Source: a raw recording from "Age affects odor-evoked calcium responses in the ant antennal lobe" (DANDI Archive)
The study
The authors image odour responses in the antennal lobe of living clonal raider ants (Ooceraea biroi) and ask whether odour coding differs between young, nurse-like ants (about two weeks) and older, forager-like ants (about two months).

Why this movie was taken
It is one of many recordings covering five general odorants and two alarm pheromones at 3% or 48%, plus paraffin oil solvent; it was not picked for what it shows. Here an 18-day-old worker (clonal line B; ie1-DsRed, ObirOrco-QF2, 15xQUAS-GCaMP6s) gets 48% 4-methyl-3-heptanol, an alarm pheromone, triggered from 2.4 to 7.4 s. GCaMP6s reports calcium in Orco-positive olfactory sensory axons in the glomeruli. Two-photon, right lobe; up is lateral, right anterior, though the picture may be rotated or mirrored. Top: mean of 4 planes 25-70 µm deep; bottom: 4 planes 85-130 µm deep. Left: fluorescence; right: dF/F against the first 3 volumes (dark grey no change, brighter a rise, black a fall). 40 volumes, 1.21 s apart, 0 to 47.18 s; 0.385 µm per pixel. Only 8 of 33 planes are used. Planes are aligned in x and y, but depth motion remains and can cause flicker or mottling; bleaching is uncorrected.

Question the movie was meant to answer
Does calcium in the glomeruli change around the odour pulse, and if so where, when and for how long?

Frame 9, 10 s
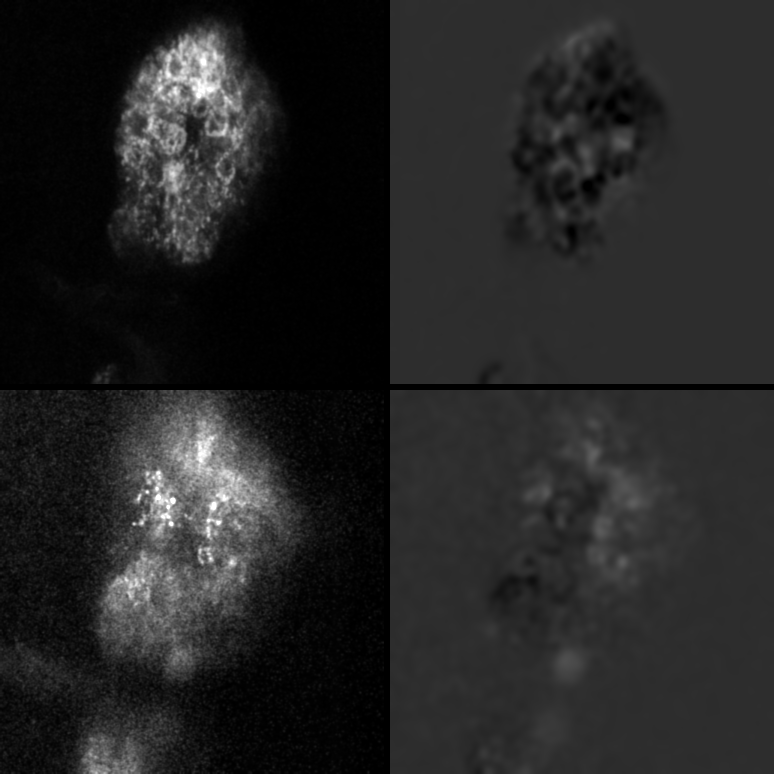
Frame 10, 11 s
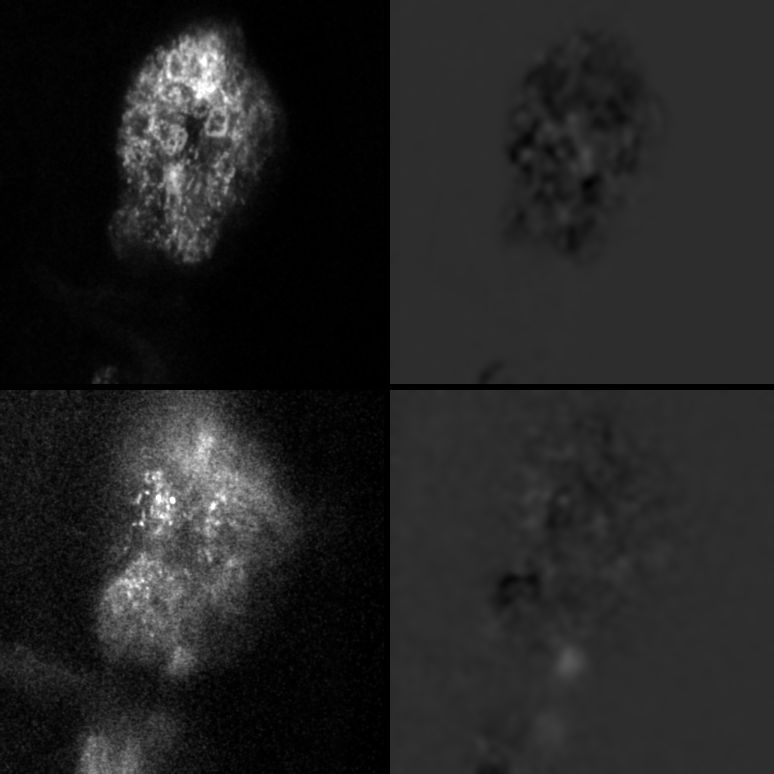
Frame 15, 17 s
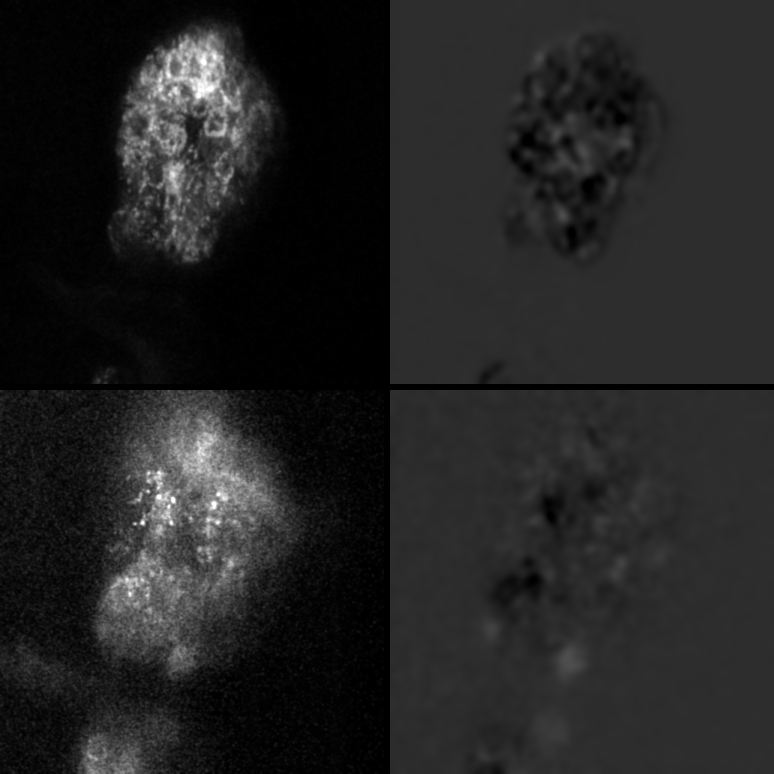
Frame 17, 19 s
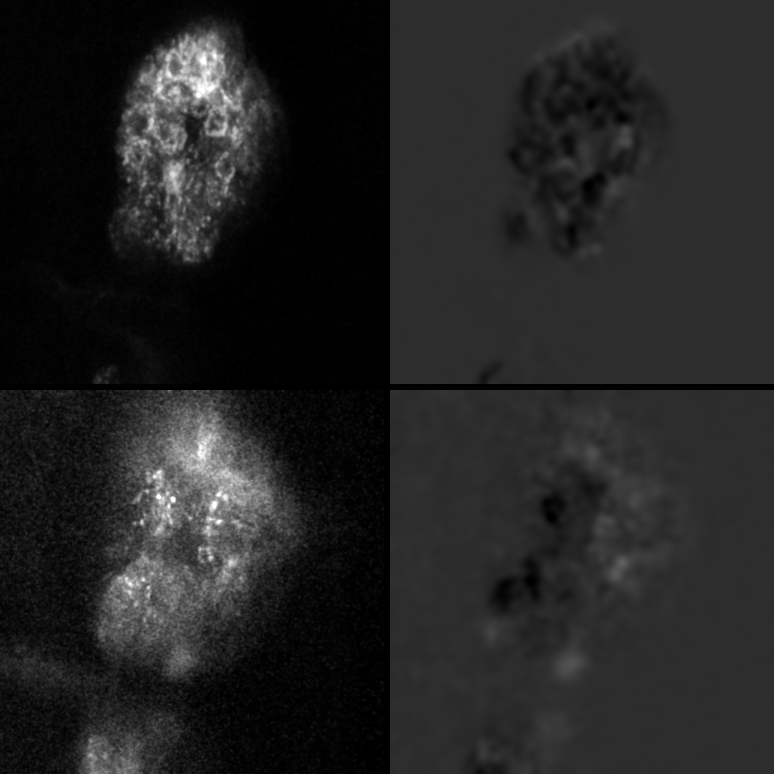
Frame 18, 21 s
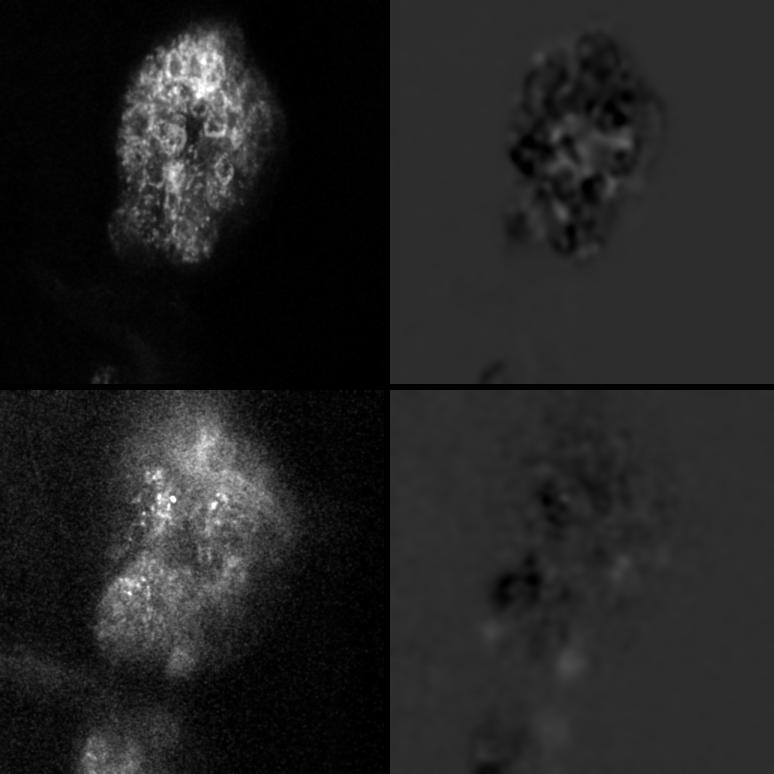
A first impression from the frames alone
A single deep glomerulus-like site responds late and for far longer than the 5 s alarm-pheromone pulse. Seen: the site is at baseline at 7 s, about 50% up at 8 s, holds roughly 70-84% from 10 to 19 s, then declines stepwise to baseline by about 33 s. It stays in place while the anterior axons and shallow lobe swing in and out of position. Known: GCaMP6s alone normally decays within a few seconds after firing stops. Inference: Orco-positive terminals keep receiving input for about 10 s after the command ends. Lingering odour, slow clearance of ligand near the receptors, or self-sustained firing could each cause this. A flat top followed by a slow ramp down would also fit saturated receptors as odour washes out. The shape could therefore matter for how long an alarm state is signalled to the brain. One trial cannot link it to the odour.

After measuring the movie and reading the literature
Deep spot's pheromone response outlasts the pulse
In one trial, a spot about 10 micrometres across deep in a young ant's smell centre brightened as a 5-second puff of alarm pheromone was ending and stayed bright for about 20 seconds; three of five other recordings also held a deep spot with a long response, so this looks ordinary here, though its cause is untested.

What cannot be tested comes first: there was no odour measurement, no solvent or same-ant repeat, no 3% trial of this odour and no full depth stack. The time course is therefore seen; its cause is not.

The response is real, in one site of one trial. In the deep planes of this 18-day-old ant, a spot about 10 µm across, the size of a glomerulus, is quiet until 6 s, begins to brighten at 7.3 s, holds between +75% and +108% from 9.7 to 20.6 s, and is back near baseline by about 33 s. It exceeds all 641 random sites in its own lobe, and x-y shifts and other movement proxies explain little of it. Averaging four planes could not create the step by itself, but it could let a depth shift mimic one; that is unlikely rather than excluded. The first reader missed a weaker companion about 22 µm away, which does not pass the strictest random-site comparison.

The lateness is ordinary. The authors take frames 1-5 as baseline because responses are typically not yet detected, and the peak from frames 9-14. Deep sites in the other odour trials mostly reach half-height at 6-8.5 s. Whether the 3 s delay in the Methods is the pre-trigger interval or a further lag is unclear.

The length is not peculiar to this site either. Of five other movies, three have a deep site that beats every random site and outlasts the pulse: the same odour in another young ant, 4-methyl-3-heptanone in an old ant, and one propionic acid trial. A second propionic acid trial and 3% ethanol do not. These sites are not shown to be the same glomerulus.

For the cause, the evidence is mixed. At the main site, an input of about 16-18 s with a 4-6 s decay is clearly better than a 5 s input with slow decay. Yet the companion in the same trial prefers a short input with slow decay, and the second ant is only weakly decisive. Lingering odour is still the simplest main account, at about 60%, but it does not by itself explain sites that differ in shape; receptor-specific persistence stays open at about 22%.

The nearest paper is the source, which by its captions plots time series of six alarm-responsive glomeruli against the 5 s bar; I could not view them. Prolonged sensory-axon calcium after well-controlled pulses is already described in Drosophila. What is left is the duration at one site in one trial: a real case of a known kind, of low interest without an odour measurement.

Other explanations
1. Receptor- or glomerulus-specific prolonged firing after the odour has gone: about 22%. For: the two sites in this trial differ in fitted shape; prolonged ORN-axon calcium after near-rectangular, PID-measured pulses is published in Drosophila (PMC5960692). Against: long responses to several odours; no odour measurement to show that ligand had gone.
2. Slow calcium clearance or GCaMP6s after a roughly 5 s input, as sole cause: about 10%. For: fits the companion as well and the second ant nearly as well. Against: the main site's plateau.
3. A bright structure entering from another depth: about 5%. For: depth motion is uncorrected and planes are 15 µm apart. Against: fixed position, weak link to movement proxies, similar timing in another ant.
4. Spontaneous, airflow or solvent response: about 3%. For: one trial, no solvent movie. Against: onset like other odour trials; nothing comparable in 3% ethanol; the authors checked each ant for a constant baseline under paraffin oil.
Receptor saturation with slow washout is a form of the best explanation and was not separable.

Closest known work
PMC11265976 (opened): nearest; same dataset, odour and dose, with mean glomerular time series and areas. Left as new: only the stated duration at one site in one trial, which its Figure 3 may already show.
PMC5960692 (opened at passages): Drosophila ORN axons show 'prolonged' calcium responses that start with the odour and outlast it, with PID-checked near-rectangular pulses, 10 s long for the ORN data; differs in species, odours and indicator, and in having measured delivery.
PMC3499765 (opened at passages): Drosophila OSN dynamics depend on receptor type, IR neurons following long pulses better; short stimuli.
PMC11449909 (not opened, abstract opening only): moth pheromone ORNs encode stimulus duration under sharp pulses.
PMC13733831 (opened; only 2,027 characters available): spontaneous calcium activity in developing OSNs of this ant.
The earlier ant imaging study cited as reference 18 was not found; an id I tried is not in the open collection.

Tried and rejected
Depth motion as cause: two similarity proxies, lobe brightness and x-y shifts, all weakly related apart from a shared slow trend; true depth untested. Random-site null: passed by the main site, not against the maximum by its companion. A 5 s input with slow decay: rejected for the main site, not for the companion, weakly for the second ant. An earlier claim that the companion has nearly the same time course was dropped: half-off matches in the raw trace, fitted shape does not. Shallow peaks in a check were discarded as edge or mottling artefacts, since the 3% ethanol trial has similar ones. A shallow site at (154,196) peaked at 6-7 s and faded by about 22 s; if real it speaks against odour staying equally long everywhere, but it lies in mottled tissue. Half-maximum diameters in other movies (3-5 µm) are unreliable. Positions could not be matched to named glomeruli.

